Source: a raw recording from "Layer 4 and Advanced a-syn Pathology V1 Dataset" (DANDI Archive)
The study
Alpha-synuclein preformed fibrils (PFFs), which seed Lewy-like aggregates, were injected into mouse primary visual cortex (V1), and neuronal calcium was imaged there in vivo months later.

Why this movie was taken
It is one of many recordings made to follow activity at an advanced stage, 11-13 months after injection. This is live Thy1-jRGECO1a mouse 1223 at 12 months; the file does not say whether it got fibrils or was a control. The run is labelled DG, read as drifting gratings; stimulus times are not stored. Two-photon imaging of jRGECO1a, a red calcium indicator in excitatory neurons that brightens when they fire; it does not label aggregates. Left: fluorescence, fixed contrast. Right: same field, dF/F against each pixel's 30th percentile in this clip, 0% (black) to +67% (white); fine speckle is noise, embossed edges are tissue motion. The clip is 59.6 s, 150 frames, from raw frames 31-630 of 1500 taken at 10 Hz, 4 averaged per frame (0.4 s), then smoothed in time and space, so brief events are blurred. Frames were rigidly aligned (largest shift 2 px). Spatial scale not recorded; the view may be rotated or mirrored.

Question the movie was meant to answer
How does activity of excitatory V1 neurons vary, in which cells and when, during a visual stimulation run?

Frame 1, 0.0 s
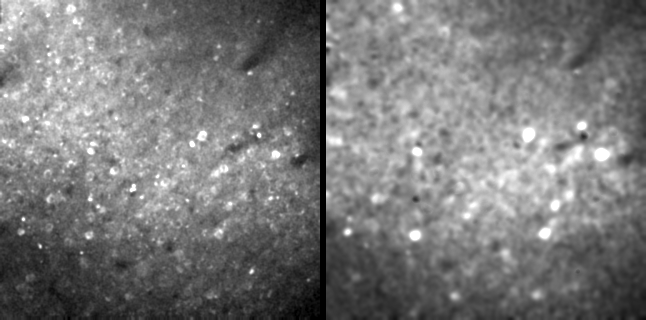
These are excitatory neurons of mouse primary visual cortex, packed among their own dendrites and axons (the neuropil) and crossed by blood vessels, which carry no indicator and appear as dark streaks. When a neuron fires, voltage-gated channels admit calcium, jRGECO1a binds it and brightens, and the signal falls as calcium is pumped out and the indicator releases it. In V1 of other Thy1-jRGECO1a mice the half-decay is only 0.11-0.18 s (PMC6181368), so here time smoothing largely sets how fast a fade can look, and a soma bright for well over a second is probably still firing. In healthy V1, each neuron prefers certain grating orientations, so a stimulus drives a sparse subset. The run asks which cells fire and when, a year after injection; fibril or control status is unknown, and aggregates are not labelled.

The network is already active. About ten somata stand far above their own baselines, several saturating the dF/F scale, while most neighbours, many visible as rings with indicator excluded from the nucleus, do not stand out. The neuropil is also raised across the middle of the field, which may reflect shared synaptic and axonal input; but the baseline comes from the whole clip, so bleaching would lift the start as well. Resting brightness is a poor guide to firing: one compact bright spot left of centre is dark in dF/F. It may be an unresponsive cell, autofluorescent lipofuscin, or jRGECO1a accumulated in lysosomes, which raises resting signal and blunts responses (PMC4846379). Without stimulus times, this could be a grating response or spontaneous activity.

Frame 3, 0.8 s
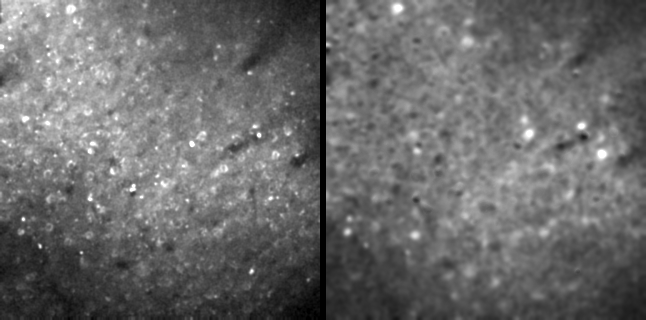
Most of the active neurons are now recovering from a burst that was already under way when the clip began. Their somata fade together over 0.8 s: two neurons in the lower right part of the field drop nearly to the level of the surrounding neuropil, and the two active cells left of centre dim strongly. This is about as fast as the time smoothing allows, so firing in these cells probably slowed or stopped near the start. The central neuropil dims with them by about 8%, faster than steady bleaching would do, so shared synaptic and axonal activity probably made up part of its earlier rise. Most of the elevation remains, however, and a slow loss of signal through the clip could explain that part.

The recovery is not uniform. The neuron near the upper left edge stays bright, as does one beside the vessel on the right, probably because they keep firing. Meanwhile a cell near the top and another just above the bright central neuron brighten as the rest decline, so different neurons are active at different times. A grating ending or changing could cause this, but so could the end of a spontaneous event.

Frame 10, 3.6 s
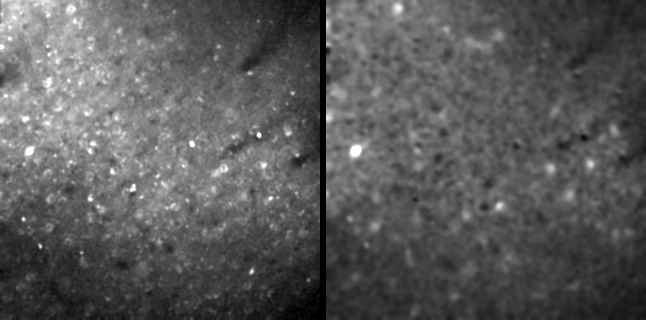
The network is handing activity from one small set of neurons to another. In the central pair, the lower neuron fades after 1.2 s as its upper neighbour peaks at 1.2-1.6 s, and both are near background by 2.4 s. A neuron beside the right-hand vessel is bright at 2.4 s and nearly gone by 3.2 s. A neuron near the left edge then switches on at 2.8 s and saturates by 3.2 s, and two weaker cells appear in the right half of the field. These neighbours firing at different times probably have different stimulus preferences or inputs, though spontaneous activity would look similar.

The upper-left neuron stays bright for about 3 s before dimming, far longer than one burst's decay, so sustained or repeated firing now seems more likely than a large initial calcium load alone. A lower-left soma also stays raised until about 2.4 s. The neuropil dims slowly across the field, by about 6%, while individual neurons fire strongly; less pooled activity and gradual bleaching could both contribute, and this slow slide cannot tell them apart.

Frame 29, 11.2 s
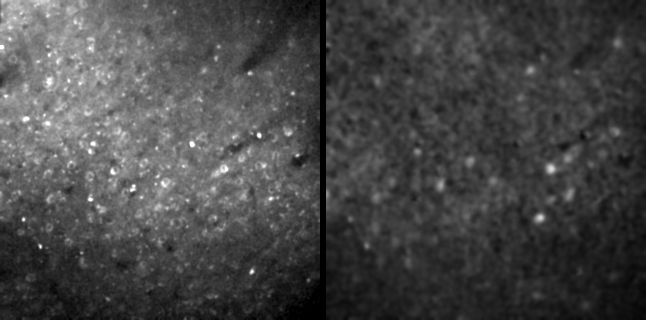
The network now works in separate bouts, each drawing on a largely different small set of neurons. By 4.8 s the saturated neuron near the left edge has faded and a cluster of three left of centre is active. These have mostly faded by 6.0 s. At 7.2 s a chain of four near the left edge lights up with scattered cells elsewhere, and at 10.0 s two upper-left neurons fire strongly. By 11.2 s the strongest responses are in the right half.

Some neurons are reused: the left-edge neuron that saturated at 3.2-4.0 s fires again within the chain at 7.2-7.6 s. One left of centre is bright at 7.2 s, dim at 8.8 s and bright again at 10.0 s, and a weakly active cell below the right-hand vessel at 3.6 s returns more strongly at 11.2 s. Recurring recruitment would fit successive gratings driving differently tuned cells, but spontaneous bouts remain possible.

The neuropil no longer simply subsides: it rises by a few percent at about 4.8, 7.2-8.0 and 10.0 s, then drops about 7% by 11.2 s. The resting cell rings keep their contrast through that drop, so shared synaptic and axonal input falling is more likely than a change of focus.

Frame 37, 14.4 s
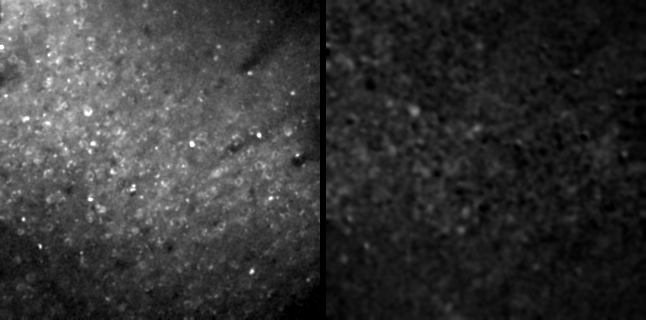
The network runs through another recruitment bout and then quiets to its lowest level so far. The strongly active right-half neurons fade from 11.6 s as a central neuron rises, peaking by 12.0 s, and an upper-left one stays active until 12.4 s. By 12.8-13.2 s a new set is active, led by an upper-central soma and a neuron below the right-hand vessel. The elongated upper-central signal may be a soma with calcium entering a proximal dendrite, or two touching cells.

The neuropil rises broadly with this set, consistent with shared input, then falls. At 14.0 s two other neurons dominate, one left of centre and one lower-central. By 14.4 s only the left-of-centre cell stands out, its soma now brighter than its earlier faint ring, and it is already decaying.

The final drop spans nearly the whole field: diffuse fluorescence falls about 12% between 13.2 and 14.4 s, while resting cell rings lose far less contrast and stay recognisable. That is what a fall in pooled synaptic and axonal activity would do, more than a loss of focus. A pause between gratings is possible but untestable here.

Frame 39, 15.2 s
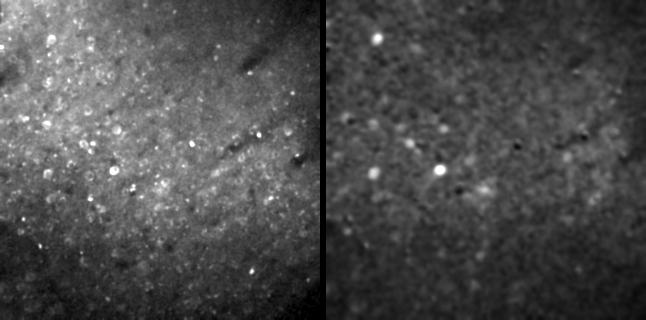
The network leaves its lull and recruits a new set of neurons, mainly in the left half of the field. Two start first: at 14.8 s a neuron near the left edge and one left of centre rise above a still-quiet background, while the cell that dominated at 14.4 s has faded. By 15.2 s the left-of-centre neuron saturates and an upper-left soma, barely raised 0.4 s earlier, is nearly as strong. Several weaker somata join between them. Jumps this fast fit calcium entry during spike bursts, and the lead of two cells probably reflects different latencies or inputs, though time smoothing blurs their onsets.

A diffuse patch below centre also brightens without a clear single soma, perhaps local neuropil or an out-of-focus cell. The wider neuropil rises about 10% in one step, consistent with shared synaptic and axonal input as the bout begins. The tissue slips sideways only by a small fraction of a soma's width, enough to sharpen the dF/F edge of the upper-right vessel but not to brighten the whole field. A new grating could have triggered this, as could a spontaneous bout.

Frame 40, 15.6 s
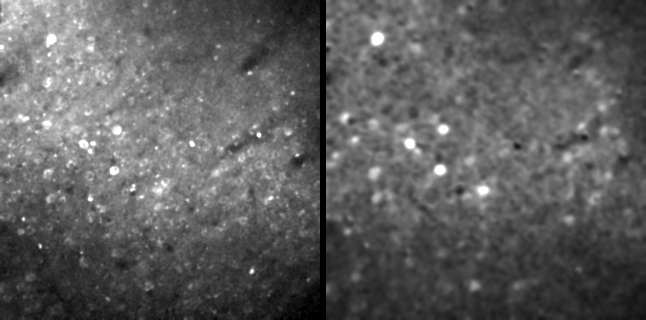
The bout that began at 14.8 s is now at its fullest so far, as neurons that were only weakly active join those already firing. Two somata between the early responders climb from moderate signal to saturation within 0.4 s. The upper-left soma also stays saturated, and a few small cells near the left edge rise. The diffuse patch below centre sharpens into a compact, saturated spot, so an active soma now looks more likely than neuropil alone.

Recruitment is staggered: the left-edge neuron that helped start the bout is already dimming, while the left-of-centre one stays saturated. The first probably fired more briefly, and the second is probably still firing. A faint process trailing from the second may be an active dendrite.

The neuropil rises again across most of the field and is now almost a fifth brighter than in the 14.4 s lull, which fits shared synaptic and axonal drive recruited together with the somata. A grating response and a spontaneous bout remain indistinguishable.

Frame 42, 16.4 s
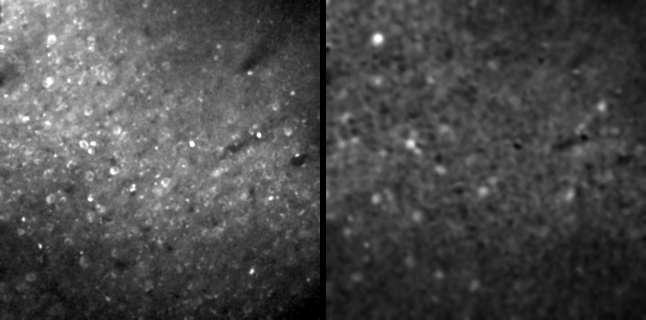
The bout that peaked at 15.6 s is ending, with its neurons dropping out one by one. The left-of-centre early responder goes first: it is well down at 16.0 s and weak by 16.4 s. The two somata that joined late between the early responders hold through 16.0 s. The upper one then falls from a filled bright disc to a dim ring by 16.4 s, while the lower one is still clearly raised. Neurons recruited first therefore tend to stop first, probably because each fires for a similar short spell. The below-centre spot also holds through 16.0 s and fades as a compact unit by 16.4 s, further supporting a single soma.

The upper-left soma remains bright throughout, so firing probably lasted longer there, although saturation hides its true peak. Meanwhile, a small cell up and to the right of the right-hand vessel brightens at 16.0 s and persists, so activity is not ending everywhere.

The neuropil falls over both steps, by about 7% in all, consistent with waning shared input. Grating offset or spontaneous termination would both fit.

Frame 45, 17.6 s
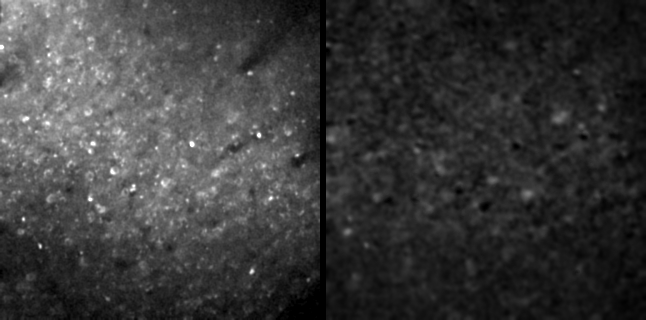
The network finishes its bout and drops into another lull after a brief handover to a few other neurons. The upper-left soma falls from saturation to a faint disc by 16.8 s and is lost by 17.2 s. The left-of-centre early responder lingers weakly until 17.2 s, far longer than the indicator's decay, so it probably kept firing at a low rate. As the compact below-centre soma dims, its immediate upper-right neighbour, already raised at 16.4 s, stands out at 16.8 s, holds through 17.2 s and is fading at 17.6 s. Adjacent neurons firing in turn probably receive different inputs or have different tuning. A lower-left soma stays raised meanwhile, and a broader signal above the right-hand vessel appears at 17.2 s and outlasts the drop, perhaps from a slightly out-of-focus soma.

The neuropil falls about 5% across the field in the last step, while the resting cell rings keep their contrast. A drop in shared synaptic and axonal activity is therefore more likely than a loss of focus. Similar lows at 11.2-12.0 and 14.4 s suggest a repeating cause, possibly grating cycles, though three lows cannot establish a rhythm.

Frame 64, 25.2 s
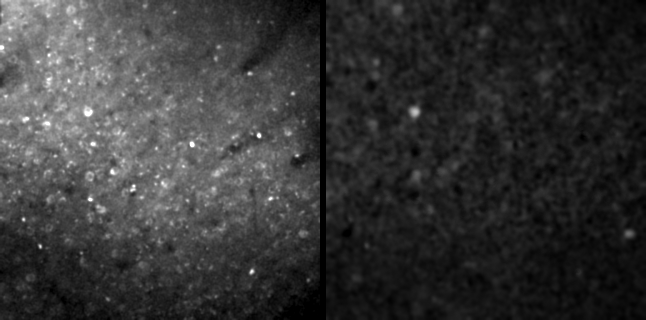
The network stays in a long, sparse state, with a few neurons firing in turn and no return to the broad activity of 15.6 s. The quiet deepens through 18.8-20.0 s, when only a few weak somata stand out. A left-hand neuron then leads a scattered group at 21.6-22.0 s, several of which, including that leader, also fired together at 10.0 s, so this ensemble is probably sharing a preferred input. By 22.8 s it has faded and two neighbouring somata left of centre are active together. Both are near background at 24.0 s, when a lower-right neuron dominates; it is still dimly visible at 25.2 s as an upper-left-of-centre soma changes from a ring to a bright, filled disc.

The neuropil is not flat. It lifts slightly at 21.2 s and by about 10% between 22.4 and 23.2 s, then falls again by 24.4 s, so weak shared activity continues through the quiet. The strongest single-cell responses come as that background falls, which shows that strong firing in one cell does not require widespread co-activation. Weakly driving gratings or reduced arousal could both contribute to the sparseness.

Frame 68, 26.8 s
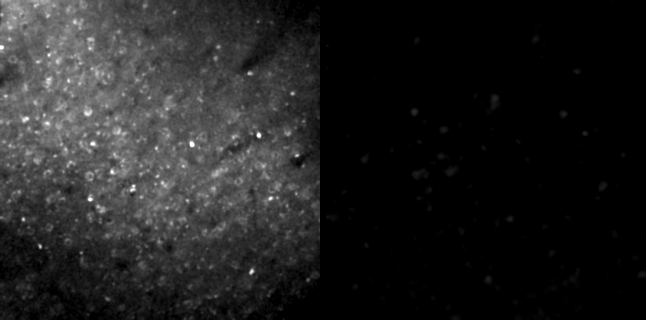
One neuron carries most of the strong activity in this otherwise sparse state. The upper-left-of-centre soma, already rising at 25.2 s, saturates at 25.6-26.0 s as the lower-right neuron fades. It is the cell that was last to stand out at 14.0-14.4 s, now firing strongly again about 12 s later, probably in a sustained burst. An upper-central soma joins more weakly from 25.6 s and lasts through 26.4 s, while a diffuse patch left of centre rises with it, perhaps local neuropil or slightly out-of-focus cells. The main soma then dims, from a filled disc to a bright-edged ring, consistent with calcium clearance after firing stops.

The diffuse signal across the whole field falls about 14% by 26.8 s. The loss follows the local density of labelled tissue, while cell rings and compact bright spots barely lose contrast, so a fall in pooled synaptic and axonal activity explains it better than a focus or laser change. Because dF/F is cut off at zero, the remaining somata look fainter than they are: the main cell is still above its surroundings at 26.8 s. The drop is a real lull in shared activity, though it cannot be read as total silence.

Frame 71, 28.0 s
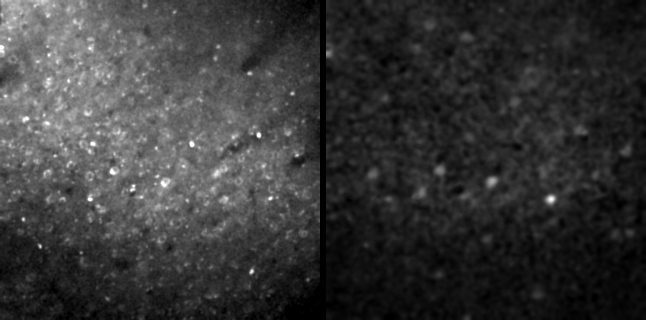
A few neurons start a new sparse bout as shared activity returns. A soma below the right-hand vessel leads: it is already the clearest spot at 27.2 s, while the rest of the field is still dark, and it is strongly active by 27.6 s and stays so through 28.0 s. This local rise fits calcium entry during a spike burst. A left-of-centre soma climbs more gradually, and a central one appears abruptly at 28.0 s, its earlier ring now brighter in raw fluorescence. These staggered onsets probably reflect different inputs or tuning.

The upper-left-of-centre soma that dominated at 26.0 s remains near background even as the field recovers, so its firing probably did stop.

The background returns nearly everywhere, rising about 15% within 0.8 s, together with the new somata. The same cell rings are visible before and after, only with more haze around them when the neuropil is bright, so renewed synaptic and axonal drive is the simplest reading. A grating appearing could cause this joint onset, but its timing is unknown.

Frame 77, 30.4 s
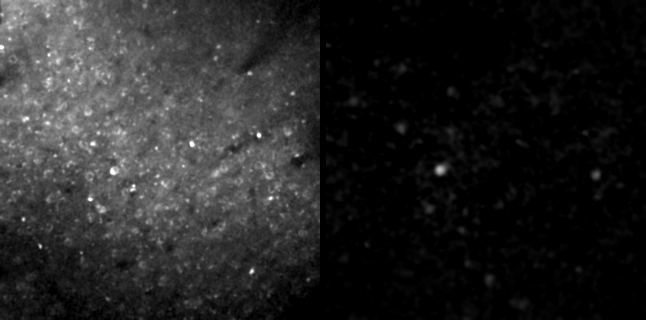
The sparse bout passes from one neuron to the next, then to a second weak group. The soma below the right-hand vessel is already fading at 28.4 s and gone by 28.8 s, so its burst was brief. The central soma peaks at 28.4-28.8 s, then dims to near background by 29.6 s, consistent with calcium clearance after firing stops. At 29.2 s it is almost alone in standing out.

The left-of-centre soma that was moderately active at 28.0 s had faded by 28.8 s, but it climbs again from 29.6 s and stays strong through 30.4 s, probably a second, stronger burst. Two upper-left somata and a lower-central one accompany it, and a right-edge soma joins at 30.0 s. Both upper-left somata and the lower-central one also fired as a group earlier, at 10.0 and 21.6-22.0 s, so they probably share inputs or tuning.

The background slides down from 28.4 s, by 2-3% per frame at the end. It looks abrupt at 30.4 s only because dF/F is cut off at the baseline it then crosses. Shared synaptic and axonal activity is probably waning again. The right-edge soma brightens against that fall, supporting genuine firing.

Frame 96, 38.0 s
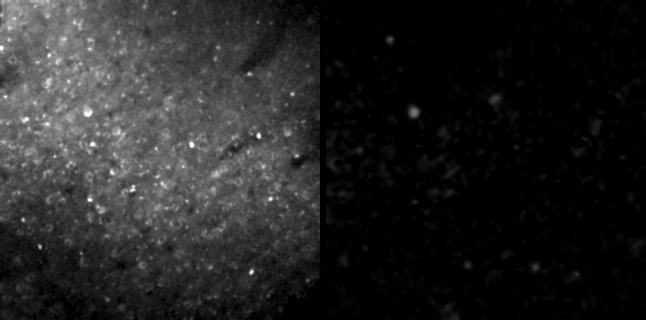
The network continues as sparse, rotating activity, and its shared background now beats at about 4 s. The neuropil is lowest at 30.8 and 34.8 s, as it was at 26.8 s, and highest near 32.0 and 36.0 s, with swings of up to about 12%. The tissue moves by far less than a soma's width, giving the paired edges at 36.8 s, but that cannot dim the whole field while cell rings keep their contrast. A regular cycle of gratings and pauses would drive such a beat; an internal rhythm is not excluded.

Within it, small and largely different groups fire. The left-of-centre soma that dominated at 30.4 s is near background by 31.2 s. A top-central neuron is raised from 31.6 to 33.2 s and again at 35.6-36.4 s, two bouts about 4 s apart. A lower-central soma stays raised from 35.6 to 36.8 s, too long for indicator decay, so it probably kept firing. A lower-left soma also rises at 32.8 s and 35.2-36.4 s.

An upper-left-of-centre soma is active at 32.8 s, not evident at 34.4-36.8 s, and strongest at 38.0 s, when its ring is again a bright, filled disc, 12 s after its peak at 26.0 s. That could reflect a repeated preferred grating.

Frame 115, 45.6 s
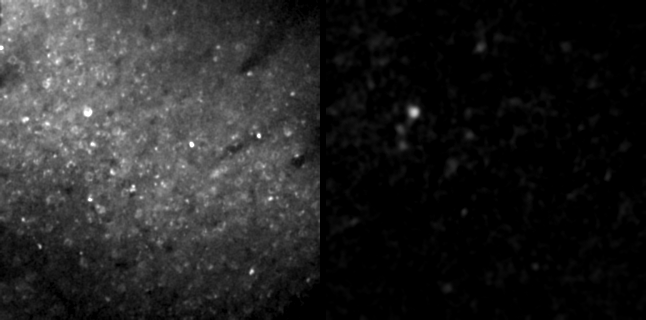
The network stays sparse and rotating, and the upper-left-of-centre neuron returns to dominate it. Its soma reverts from a filled disc to a ring by 39.2 s, is at most faintly raised through 44.4 s, and is a bright disc again at 45.6 s, stronger than at 38.0 s. Its gaps, 12.0 s from 26.0 to 38.0 s and then 7.6 s, are close to three and two beats of the 4 s background cycle, so they are compatible with a preferred grating recurring in shuffled order, though spontaneous bursts remain possible. Two weaker spots just below it could be neighbouring cells or a dendrite.

In between, other neurons take turns. A lower-right soma, the one that dominated at 24.0 s, fires a strong burst peaking at 40.8 s. A lower-central one follows at 41.6 s, a lower-left one at 42.0-42.4 s, and a scattered right-half group at 44.4 s, including one whose ring brightens in raw fluorescence. An upper-left soma is raised from 43.2 to 44.4 s, probably from sustained or repeated firing.

The background falls to another low at 38.8 s, 4.0 s after the last, while resting rings persist, so shared activity probably ebbs again. Its swings are then only a few percent until 45.6 s, so the cycle is less clear here.

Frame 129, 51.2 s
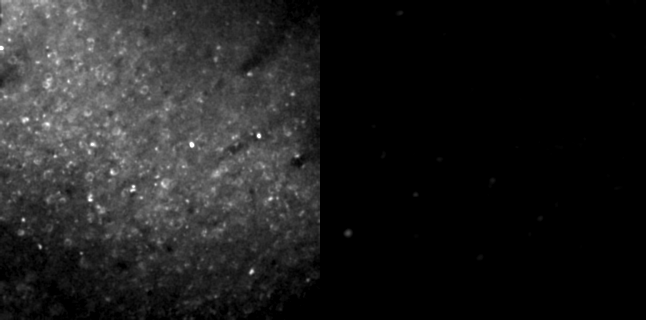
The network recruits one more scattered group, then its shared activity ebbs. The dominant upper-left-of-centre soma is nearly back to background by 46.4 s, so its burst was short. At 47.6 s a central soma and one at the right edge are raised. By 48.0-48.4 s the central one is fading and the right-edge soma is the strongest in the field, joined by an upper-central neuron whose ring brightens in raw fluorescence, a pair near the right-hand vessel and an elongated upper-left signal, perhaps two touching cells. The background rises with them, by about 13% from 46.8 to 48.0 s, so this joint activity probably reflects shared drive, whether from a grating or spontaneous.

The diffuse signal then falls about 14% from 48.4 s to its low at 50.8 s, 4.0 s after the low at 46.8 s, while resting rings stay crisp. That favours a lull in synaptic and axonal activity over a change of focus, with slow bleaching making the later lows look deeper. Some neurons still fire through it: a lower-left soma brightens as a whole disc between 50.4 and 51.2 s while cells around it keep their outlines, which supports real firing.

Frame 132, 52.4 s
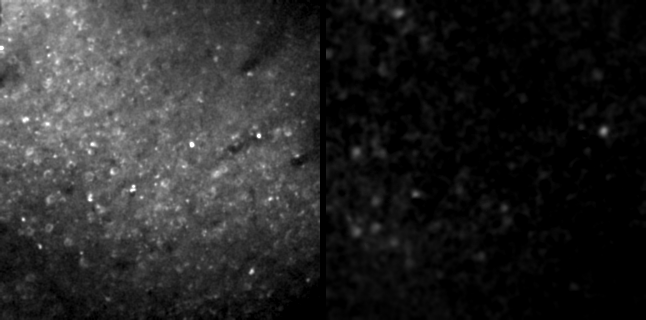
The network shows another brief bout as shared activity recovers from its low. The background rises about 12% in 0.4 s at 51.6 s, and an upper-left, a left-of-centre, a central and a lower-central soma are raised with it, the central one with a visibly brighter ring. Activity then shifts: near the left edge one soma leads and its neighbour takes over by 52.4 s, while a soma right of the right-hand vessel rises at 52.0 s and holds as the others fade. The background falls again at 52.4 s, so that persistence supports real firing.

The joint return of neuropil and somata fits a new wave of shared input, and cell outlines stay in place through it, so no change of focus is needed. The lower-left soma that stood out at 51.2 s remains raised at 51.6 s and fades over the next second; it only seems to vanish because the surrounding neuropil brightens around it. Its adjacent neighbour is recruited as it fades, by 52.0 s, again showing adjoining neurons firing in turn. A grating onset could produce this bout, though its timing is unknown.

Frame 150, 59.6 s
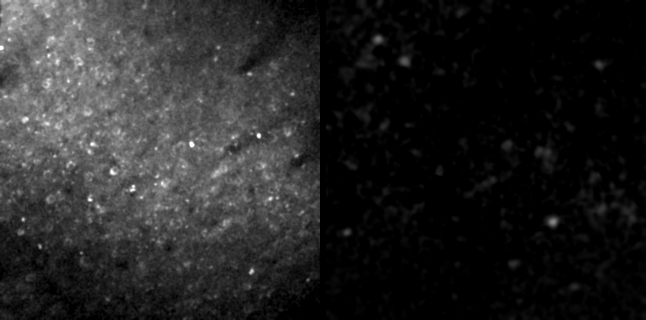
The network stays sparse, and the upper-left-of-centre neuron, apparently the one that dominated at 26.0, 38.0 and 45.6 s, returns with its strongest burst. Its soma is unremarkable at 56.0 s, a bright filled disc at 57.2-58.4 s, and a ring again by 59.6 s. That plateau far outlasts the indicator's decay, so the cell probably kept spiking for over a second. It peaks about 12 s, or three background cycles, after 45.6 s, and it stays bright at 58.4 s while the neuropil falls, as in its earlier bursts.

Other neurons take weaker turns: an upper-central soma at 53.6 s, two in the right half at 56.0 s, and a lower-right one at 59.6 s. The lower-left soma from 51.2 s is raised again at 54.0-55.6 s and at 59.6 s, and outlines around it hold, so it is probably a second repeatedly firing neuron.

The background dips shallowly around 54 s and deeply, by about 14%, at 58.8 s, eight 4 s cycles after 26.8 s, while rings remain visible. This looks like recurrent ebbing of shared input, as a regular grating sequence would give. The clip ends with activity carried by few cells at a time; neither grating tuning nor a fibril effect can be inferred from it.

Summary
Excitatory V1 neurons take turns firing over a shared background that rises and falls. Spikes admit calcium, jRGECO1a brightens and a soma's ring fills to a disc, then fades. In V1 of other Thy1-jRGECO1a mice the half-decay is 0.11-0.18 s (PMC6181368), so somata bright for over a second here are probably still spiking. The clip opens with about ten strongly active somata at 0.0 s, and most recover by 0.8 s. Activity then passes among small, partly overlapping groups (2.8-13.2 s). After a low at 14.4 s, a second broad bout builds by staggered recruitment, peaks around 15.6 s and ends by 17.6 s. From about 18 s activity is mostly sparse; strong somatic events fall from about 5.7 to 2.1 per second, more than bleaching should cause, although fluorescence drops about 30% over the minute and unresponsive spots dim in proportion. One upper-left-of-centre neuron repeatedly dominates, at 14.0, 26.0, 38.0, 45.6 and 57.2-58.4 s. Diffuse neuropil signal falls by 10-15% to lows at about 26.8, 30.8, 34.8, 38.8, 46.8, 50.8 and 58.8 s, while cell rings keep most of their contrast. These are probably lulls in pooled synaptic and axonal activity rather than focus shifts, and they recur at about 4 s.

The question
Partly answered. Activity varies from broad co-activation (0.0, 15.6 s) to sparse, rotating firing (25.2, 38.0, 59.6 s). At any moment few somata stand out; many fire briefly and some recur, most clearly the upper-left-of-centre neuron, a lower-left one (10.4, 42.4, 51.2 s) and a small group active together at about 10, 22 and 30 s. The 4 s beat probably follows the stimulus. Four other grating recordings, two from this mouse, also have their strongest fluctuation at 4.0 s, though one only weakly, and a spontaneous run from another mouse lacks it. In other mice, V1 neuropil responds to gratings more reliably than nearby somata (PMC5519560). Without stimulus times, onset, tuning and individual responses still cannot be assigned. Slow bleaching inflates the opening dF/F, and smoothing hides brief events. With one animal of unknown treatment and unlabelled aggregates, the movie cannot show a fibril effect.

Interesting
1. The upper-left-of-centre neuron's main peaks are about 12.0, 12.0, 7.6 and 12.4 s apart, near whole multiples of 4 s, and most of its weaker peaks (9.6, 18.0, 29.6 s) share the same phase; one at 32.8 s does not. A preferred grating recurring in a shuffled sequence could do this, as could bursting paced by the network. Recurrence is fairly certain; the phase match was noticed after the fact. Align the full run to stimulus logs and compare with grey-screen activity.

2. Several compact spots stay bright in raw fluorescence without matching dF/F responses (0.0-59.6 s). They could be lipofuscin, jRGECO1a accumulated in lysosomes (seen in V1 neurons, PMC4846379, and in Thy1 lines, PMC6181368) or unhealthy filled cells. Their persistence is clear; their identity is a guess. Test with spectral imaging and post-mortem lysosomal and phosphorylated alpha-synuclein staining.

3. Somatic recruitment broadly follows the neuropil (15.6, 28.0, 51.6 s), yet the upper-left-of-centre neuron often fires as the neuropil falls (14.0, 26.0, 38.0, 58.0 s). It may answer late in each stimulus cycle, respond to offset, or be inhibited while its neighbours are active. Confidence is moderate, because one cell carries it. Test with stimulus timing, pupil and running records, and a calcium-independent reference fluorophore.

